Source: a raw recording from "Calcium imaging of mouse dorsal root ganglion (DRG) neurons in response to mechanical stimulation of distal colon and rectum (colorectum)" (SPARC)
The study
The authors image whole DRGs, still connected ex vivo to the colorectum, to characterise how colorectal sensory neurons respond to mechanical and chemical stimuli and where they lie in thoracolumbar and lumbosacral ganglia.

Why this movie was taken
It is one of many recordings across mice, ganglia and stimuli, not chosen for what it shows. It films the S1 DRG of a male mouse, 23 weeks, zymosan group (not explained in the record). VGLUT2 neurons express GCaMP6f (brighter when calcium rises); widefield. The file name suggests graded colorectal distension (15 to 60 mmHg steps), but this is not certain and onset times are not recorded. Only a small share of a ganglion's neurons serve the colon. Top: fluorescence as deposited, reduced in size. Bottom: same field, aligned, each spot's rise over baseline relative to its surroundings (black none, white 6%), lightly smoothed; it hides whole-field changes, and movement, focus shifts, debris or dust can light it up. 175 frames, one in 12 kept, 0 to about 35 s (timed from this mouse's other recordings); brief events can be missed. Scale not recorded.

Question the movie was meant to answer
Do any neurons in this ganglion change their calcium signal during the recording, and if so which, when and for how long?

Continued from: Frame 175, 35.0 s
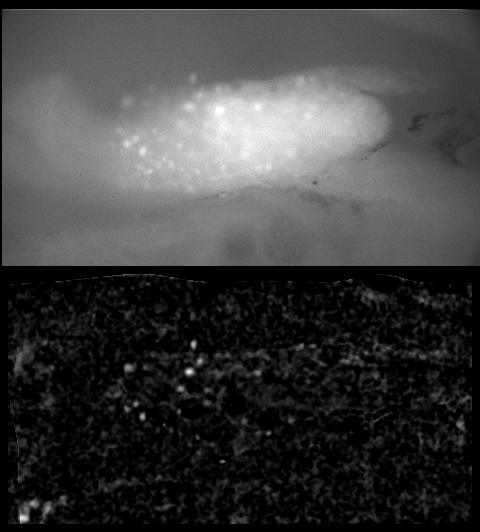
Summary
The S1 ganglion houses sensory cell bodies whose peripheral axons reach many targets, with only a few likely to serve the colon. Firing that invades a soma lets calcium in and should brighten GCaMP6f, even when neighbours stay silent. Here the ganglion was pulled four times, from about 6.3, 12.8, 19.4 and 25.8 s. Each pull was held for 5.0 s, with pauses of about 1.5 s, and displaced the tissue by about 11, 19, 20 and 23% of the ganglion's length. Published work with this kind of preparation distends the colorectum in four 5 s steps of 15, 30, 45 and 60 mmHg (PMC6513768), so the pulls probably mark those steps. Another distension recording of this ganglion has the same schedule, whereas two shear recordings show only brief, smaller shifts.

About a dozen somata looked elevated at rest, lost that signal at each pull and regained it together. A non-neuronal dark speck blurred and sharpened in step, so focus explains this best. A diffuse patch in the dense body was a dust shadow. One neuron below the upper margin did brighten while the tissue was held still.

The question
Yes, one neuron very probably changes its calcium signal. It begins to rise at about 22.9 s, 3.5 s into the third hold, gains 2 to 3% by 23.3 s, stays raised through the release, the pause and, blurred, the fourth hold, and falls to about 1% by 35.0 s. It lies beside a familiar soma that follows focus, and is not that soma.

It is probably not a simple distension response. It does not rise at the start of any step. A neuron at the same place brightens at the first step only in the other distension recording, and in a shear recording from about 1.3 to 11 s, starting about 4 s before the tissue moves. That pattern fits spontaneous bouts of firing. A second site in the dense body brightens by about 1% at 24.1 to 24.5 s; it is unconfirmed. Movement could hide brief or weak responses timed to each step.

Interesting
1. The active neuron fires in bouts of roughly 7 to 10 s or more, with or without visible stimulation. Ongoing firing could come from the colon, from another target, or from the soma itself. I am fairly sure of the activity, not of its source. Long recordings without stimulation, cutting or cooling the pelvic nerve, and retrograde labelling from the colon would separate these.

2. The pulls are a built-in marker of the stimulus and also blur the ganglion just when responses are expected. In the other distension recording the tissue is no less sharp during the pulls, which suggests a different focal depth. I am confident of the timing, less so of the pressures. Recording pressure with the video, and fixing the ganglion or imaging a volume, would recover responses lost here.

3. Somata differ greatly in resting brightness, and the brightest shows no distinct rise at 0.0, 12.9 or 35.0 s, although its core already fills the display range. Reporter level, resting calcium or depth could cause this. A calcium-insensitive co-label and high potassium would help, and potassium would also test viability.

